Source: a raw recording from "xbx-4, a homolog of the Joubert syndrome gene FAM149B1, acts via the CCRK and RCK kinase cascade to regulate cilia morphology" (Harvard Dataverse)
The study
The authors examine XBX-4, the worm homolog of the Joubert syndrome protein FAM149B1, in sensory cilia. The deposit holds GFP time-lapses of amphid, phasmid and AWA cilia in wild type and dyf-18 mutants, with kymographs and particle velocities.

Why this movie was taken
It is one of several recordings made to look for XBX-4 particle movement in cilia with and without DYF-18, the worm CCRK kinase. All recordings were deposited, including those filed as not moving or discarded, so movement should not be assumed. This is a live dyf-18(ok200) worm's head, imaged at the cilia of the AWA olfactory neuron. Grey is XBX-4::GFP from a gpa-4-derived AWA promoter (promoter and tag order inferred from the file name); dendrites and autofluorescent tissue may also appear. Single plane, one channel, 256 frames 0.301 s apart (0 to 76.7 s), 512 x 512 px, 0.133 µm per pixel. No stimulus is recorded; age, immobilisation and orientation are unknown. Lightly smoothed, fixed contrast with gamma 0.52 (brightest spots may clip), no bleach correction. Probably motion-aligned by the authors: shifting black edges and whole-image jumps or rotations can be artefacts.

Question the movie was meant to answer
Where is XBX-4::GFP in AWA cilia lacking DYF-18, and does any of it move along them, in which direction and how fast?

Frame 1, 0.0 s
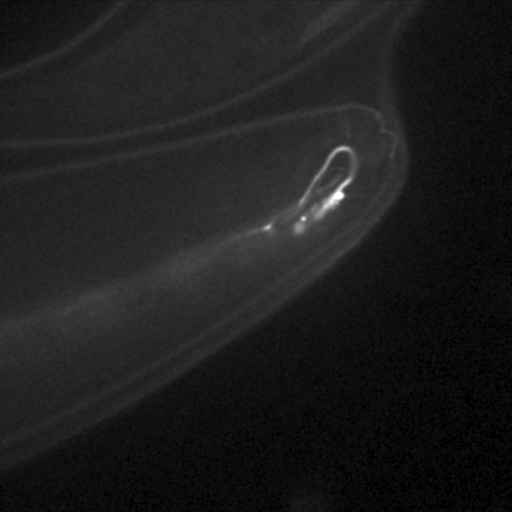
The AWA olfactory neuron sends a dendrite to the worm's nose, where a transition zone gates entry to a sensory cilium that normally branches into a tree holding odorant receptors. Kinesin-driven intraflagellar transport (IFT) trains carry cargo from the ciliary base to the tips, and dynein returns them. DYF-18, the CCRK kinase, activates the RCK/MAK kinase DYF-5 to restrain cilium length and promote AWA branching, and XBX-4 is thought to act through DYF-18 [PMC9391949]. This recording asks whether XBX-4 still reaches the cilium without DYF-18, and whether any of it travels.

XBX-4::GFP fills a long, bent, sparsely branched process. Its brightest, lumpy part ends in a small punctum and a terminal blob. From this deposit a first arm runs toward the nose, hairpins, and comes back as a thin return arm, which dims and then meets a small bright spot with a faint line trailing behind it. Only faint strands lie inside the loop. Either end could be the ciliary base. The bright deposit is the better candidate, because wild-type AWA cilia carry most XBX-4::GFP in the thick trunk below their branches, and another dyf-18 cilium leaves a bright bulb as one thick process that also hairpins. The faint line behind the spot could then be the far end of an overlong cilium, although a dendrite entering at the spot is not excluded. One frame cannot separate trapped protein from protein in transit.

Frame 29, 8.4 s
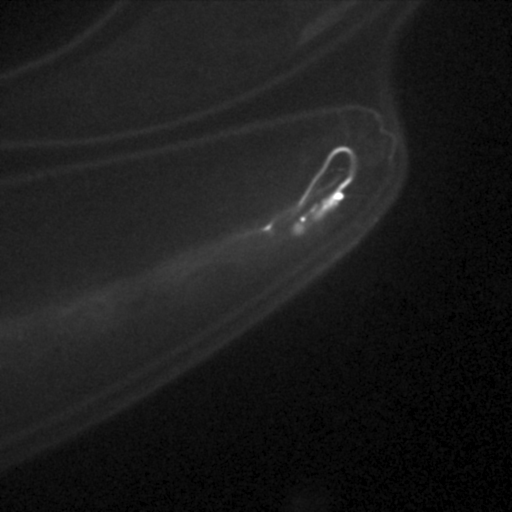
XBX-4 moves along this AWA cilium from the outset, while its brightest store stays put. Small bright particles travel away from the deposit, up the first arm, around the hairpin and down the return arm. At least three bright ones pass along the return arm in these 8 s, at roughly 1.6-1.8 µm/s, while those on the first arm go much more slowly, well under 1 µm/s. No comparable stream runs the other way. Particles so regular and directed are almost certainly IFT trains, or cargo on them, since diffusion has no preferred direction.

The direction helps to orient the cilium. In other *C. elegans* cilia, outbound trains start slowly and speed up as OSM-3 replaces kinesin-II [PMC11043347], whereas dynein-driven trains keep a fairly constant 1.7 µm/s [PMC5331336]. Movement that leaves the bright deposit slowly and speeds up with distance therefore suggests outward, kinesin-driven transport from a base at the deposit. Retrograde transport from a distal deposit is the alternative.

The deposit, the lumps and the punctum beside the terminal blob keep their positions. Most of that pool is probably bound, confined or waiting at the base.

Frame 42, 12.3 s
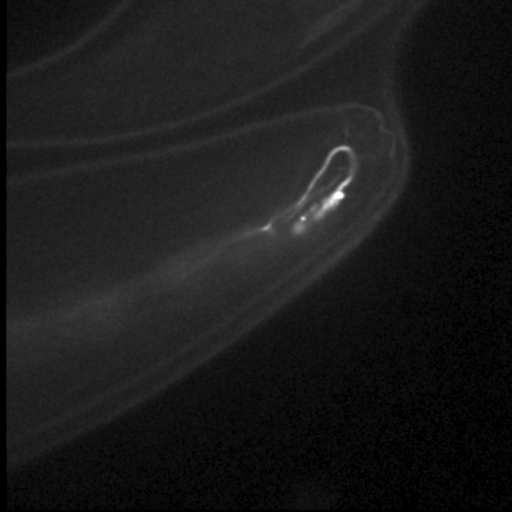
XBX-4 keeps leaving the deposit along the cilium while the store itself stays parked. Between 8 and 12 s particles again run from the first arm around the hairpin and down the return arm, in the same direction as before and at about 1.7 µm/s on the return arm. The brightest deposit, the lumps and the punctum hold their order and spacing, with the bright spot and punctum still about 5.6 µm apart. A static pool and a moving fraction therefore coexist: the trains carry only a small part of the XBX-4 present.

The line trailing behind the small bright spot is clearer than at 8 s, and so are faint strands between the spot and the loop, just as the head begins to shift by about 1 µm. A small tilt or focus change explains this better than new XBX-4 arriving.

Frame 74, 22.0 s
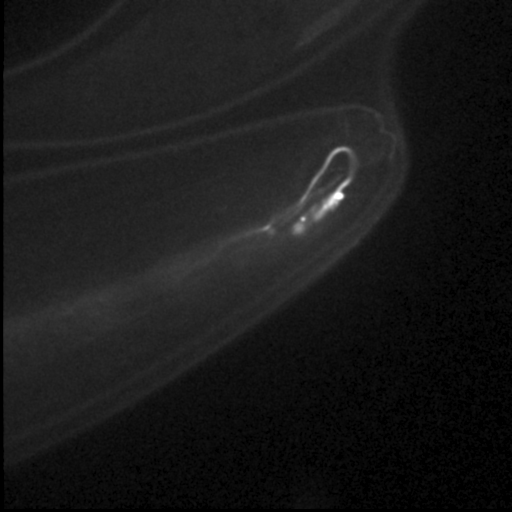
The cilium holds its XBX-4 store, now for 22 s, while trains keep travelling. A bright particle passes along the return arm near 18.5 s and another is coming down it at the end of this interval, both moving away from the deposit at about 1.7 µm/s. On the first arm, next to the deposit, the bright bands climb far more slowly, so particles still appear to speed up as they go.

The pool keeps its order and spacing and shows no obvious net growth or loss. If trains are drawing on it, departures must be small or matched by arrivals; the clipped brightest spot could hide modest changes.

Two abrupt brightness changes, near 12-13 s and 21 s, affect many parts of the cilium at once. They mark head movement and not pulses of transport, and can briefly mask trains around the hairpin. The slightly dimmer spot at the end of the return arm also fits focus and bleaching.

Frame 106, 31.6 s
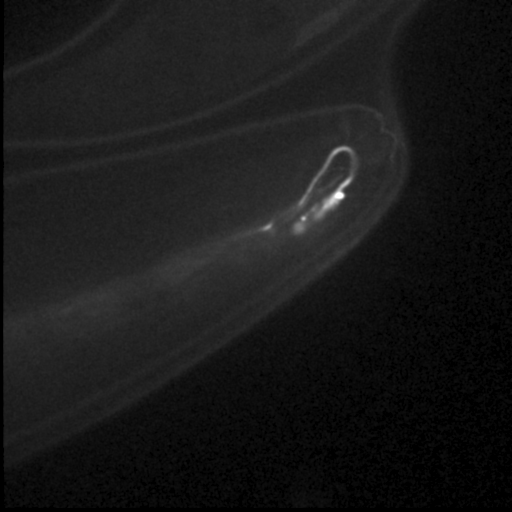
A train can now be followed nearly the whole way along the cilium. It leaves the hairpin at about 21 s, runs down the return arm, passes the small bright spot near 27 s and continues at least 4 µm along the thin line behind it by 30 s. Two or three further bright particles follow along the return arm in the same direction, at about 1.75 µm/s, and on the first arm the speed is only about 0.6 µm/s.

Crossing the spot without stopping matters. A retrograde train reaching the ciliary base should slow at the transition zone and unload there, as IFT-dynein trains do in other *C. elegans* cilia [PMC5331336]. This behaviour makes the spot an unlikely base and favours reading the trailing line as a distal part of an overlong cilium, with the base at the bright deposit. Onward transport in a dendrite remains possible without a transition-zone marker.

The deposit, lumps, punctum and blob still keep their places. The arms are slightly dimmer, as photobleaching would cause, and the loop has not grown or branched.

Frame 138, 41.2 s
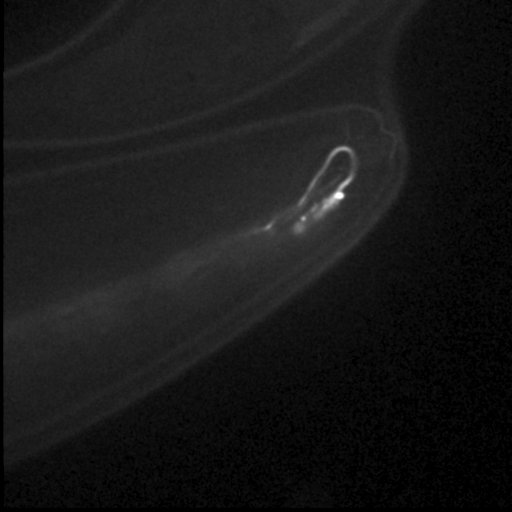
XBX-4 trains keep running outward from the deposit while the store stays in place, now for 41 s. One bright particle rounds the hairpin around 31-32 s, moves down the return arm at about 1.8 µm/s near 36 s, and reaches the small spot by about 40 s before carrying on behind it. Others follow a few seconds apart, all in the same direction. On the first arm they advance at only about 0.6 µm/s, so a train roughly trebles its speed along the way. That gradual acceleration resembles the handover from kinesin-II to the faster OSM-3 in other *C. elegans* cilia, although nothing here reports the motors.

The deposit, lumps and punctum keep their order and spacing. The spot on the return arm looks more compact, and a thin process links it to that arm. The same trains pass through this link, so arm, link and trailing line form one continuous transport track even where the signal is dim.

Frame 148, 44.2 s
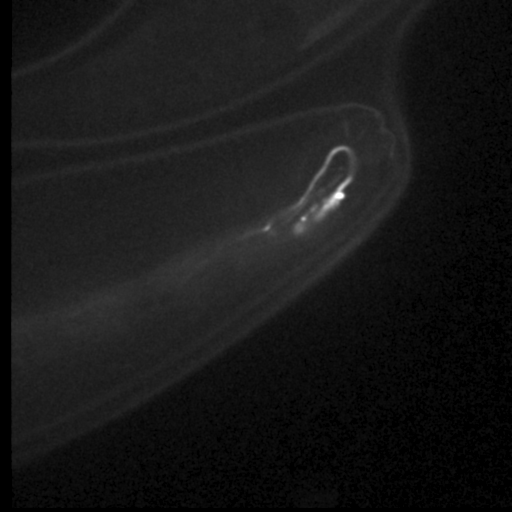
Transport continues through a small movement of the head. A bright XBX-4 particle runs down the return arm from about 41 to 44 s at roughly 1.6 µm/s, away from the deposit like those before it. From about 43.6 s the worm's head also shifts by about 1 µm, probably a twitch or drift, which the alignment largely removed. The deposit, lumps and punctum hold their spacing through both.

The return arm now runs on more continuously toward the small spot, and a second faint strand lies beside it, while the first arm near the hairpin dims. Opposite changes in neighbouring parts fit a tilt through the focal plane, because they appear within a few frames and not at the pace of the trains. The paired strands could be two ciliary branches, or one branch with another process crossing close by. If they are branches, the cilium is less simple than a single bent process, although still sparse.

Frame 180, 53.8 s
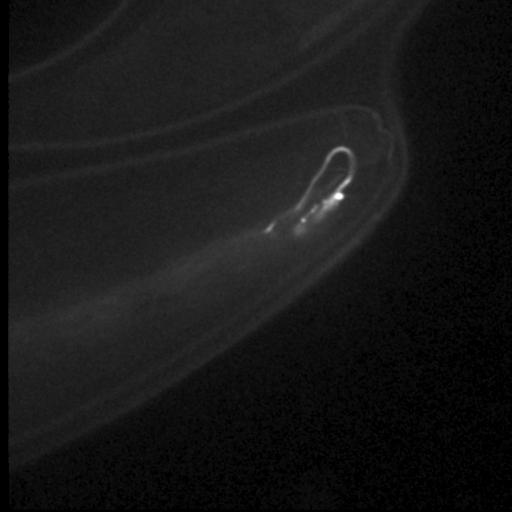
XBX-4 trains keep passing, with bright ones on the return arm near 46 and 52 s and a fainter one near 49 s, again moving away from the deposit at about 1.5-1.75 µm/s. The deposit, the lumps and the punctum keep their spacing, now for almost 54 s, so traffic has not visibly depleted or reshaped the store beyond the general bleaching. No matching stream returns toward it. XBX-4 may come back by diffusion or on dimmer trains that these images do not resolve.

The first arm near the hairpin has regained its signal while the link between the return arm and the small spot has faded, reversing the last change as a tilt through focus would. The spot now appears as a short rod about 1-1.5 µm long pointing toward the loop. It lies on the track that trains cross, so the rod is probably a stretch of cilium in better focus.

Some lumps look more like separate beads, so XBX-4 may sit in patches and not in one swollen mass. The beads themselves do not advance.

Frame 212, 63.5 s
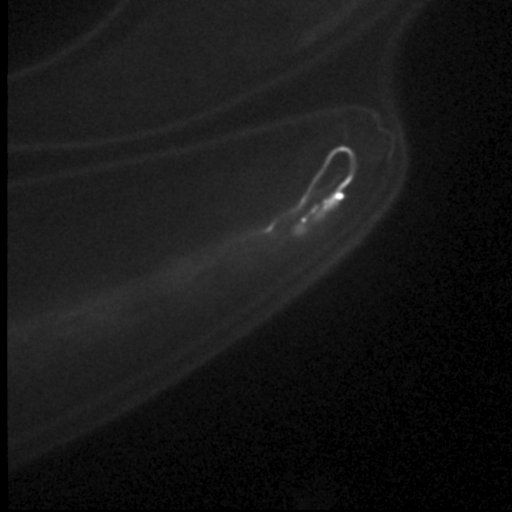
The AWA cilium still exports XBX-4 from its stationary store after 63 s. About four bright particles come down the return arm between 54 and 63 s, roughly 2-4 s apart and at 1.65-1.9 µm/s. A band on the first arm creeps from the deposit toward the hairpin at about 0.6 µm/s, taking about 10 s to cover what a particle on the return arm covers in 3-4 s. Steady one-way supply at this rate would normally maintain a ciliary tip, but no lengthening is visible over a minute.

The deposit, beads and terminal blob hold their positions. They have dimmed gradually, in step with bleaching across the tissue.

A faint process again joins the return arm to the small spot, with a thin line trailing behind it. This link has faded and returned along one path that trains also follow, which strengthens the case for one continuous cilium drifting slightly through focus.

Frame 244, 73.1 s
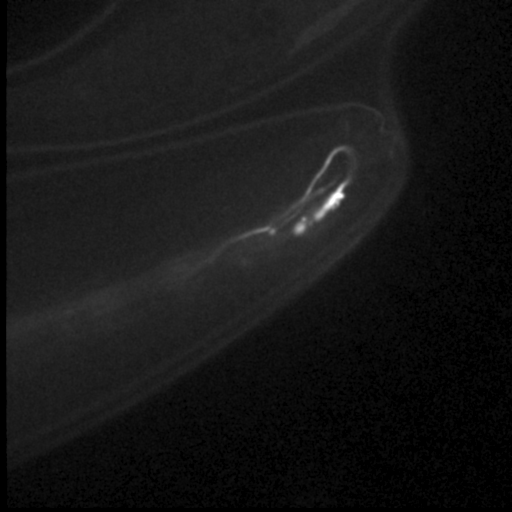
XBX-4 keeps travelling away from the deposit, with a clear particle running down the return arm near 70 s and another close behind at 73 s, although a marked tilt of the head now changes what is in focus. The change comes mainly in two steps, near 65 s and 72 s. The line behind the small spot sharpens and can be followed for at least 10 µm, while the hairpin and first arm fade. The lumps, blob and inner strands brighten at the same moments, roughly doubling or trebling. Steps this abrupt and shared fit refocusing, not XBX-4 accumulating in the deposit or draining from the arm.

At least two labelled strands now lie side by side between the spot and the loop. One is the return arm. The other starts at a small punctum beside the spot, crosses close to the return arm and runs inside the loop toward the first arm just beyond the deposit. It is probably a second branch leaving the cilium early and running back, so the cilium is sparsely branched and not a single hairpin. No direction of movement could be established on this dim strand.

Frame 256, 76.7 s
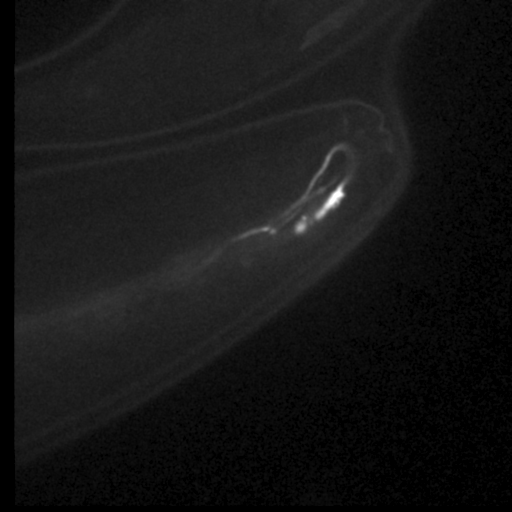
The AWA cilium ends the recording with transport still running and its XBX-4 store in place. The particle that entered the return arm around 70-73 s moves on toward the small spot at about 1.5-1.8 µm/s, while the deposit, lumps and blob keep their spacing. The two strands between spot and loop persist, so both are probably real, although a crossing process is not excluded. The first arm and hairpin fade further as the head shifts by about 1 µm.

Over the whole 77 s, about 20 bright particles pass along the return arm, one every 3-4 s, all leaving the deposit. They move at about 0.6 µm/s on the first arm and about 1.7 µm/s on the return arm, and several continue past the spot into the trailing line. XBX-4 therefore still enters and travels in an AWA cilium without DYF-18, most likely on outbound IFT trains from a base at the bright deposit. A transition-zone marker is needed to confirm that end as the base, and no return stream is resolved. Linking the bent shape, the deposit or this traffic to loss of DYF-18 needs matched wild-type recordings.

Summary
The AWA neuron's dendrite ends near the nose in a sensory cilium. In other work, kinesin and dynein carry IFT trains along such cilia, and DYF-18/CCRK activates DYF-5 to restrain length and promote AWA branching [PMC9391949]. In this dyf-18 worm, XBX-4::GFP marks a bright, lumpy deposit, a first arm running to a hairpin, and a thin return arm that passes a small spot and trails on as a faint line (0.0 s). The deposit, lumps and terminal blob keep their places for 77 s, so most XBX-4 there is probably bound, confined or waiting at the ciliary base.

A smaller fraction moves throughout. Bright particles leave the deposit, round the hairpin and run down the return arm every 3-4 s; one is followed from the hairpin past the spot between about 21 and 30 s, and another between about 31 and 43 s. Abrupt changes shared by many parts (near 12-13, 21, 44, 65, 72 and 75 s) are head movement and focus. The late view shows a second strand, so the cilium is probably sparsely branched. No growth, retraction or new branching is visible.

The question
Largely answered. Location: without DYF-18, XBX-4 is strongest in the deposit and fills the looped cilium, at least one fainter strand and the trailing line.

Movement: yes. About 20 bright particles cross the return arm in 77 s, all moving away from the deposit. Their speed is about 0.6 µm/s on the first arm, rises around the hairpin and reaches about 1.75 µm/s (median) on the return arm. No stream runs the other way; one at a third or more of this brightness should have been seen.

Anatomical direction is probably anterograde, with the base at the deposit. Particles start slowly and accelerate, as outbound trains do elsewhere [PMC11043347], and cross the small spot without unloading. The top speed is, however, above the usual 1.2-1.3 µm/s for anterograde trains [PMC3112216] and close to the 1.7 µm/s of retrograde ones [PMC5331336], so retrograde transport from a distal deposit is not excluded. Another dyf-18 recording shows a similar bulb, hairpin and outward acceleration. Two wild-type recordings showed no directional stream on the branches measured, but too few animals were compared to assign a cause.

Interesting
1. Particles roughly treble their speed along the cilium (clear at 22-44 s). They may pass from slow kinesin-II to fast OSM-3 transport. I am confident of the acceleration, while the motors are a guess. Two-colour imaging with each kinesin, and kinesin-II mutants, would test it.

2. The cilium turns back on itself and probably runs on behind the spot. It could be an overlong axoneme folded at the nose or within the sheath glia. The continuous particle tracks support one long process; whether the trailing line is cilium or dendrite is less sure. Transition-zone and tubulin markers in Z-stacks, with dyf-18 rescue, would decide.

3. The traffic looks one-way. XBX-4 may return by diffusion or on dimmer trains, or be lost at the tip. I am moderately sure that no bright return stream exists. FRAP of the trailing end and imaging of dynein would show how XBX-4 is recycled.

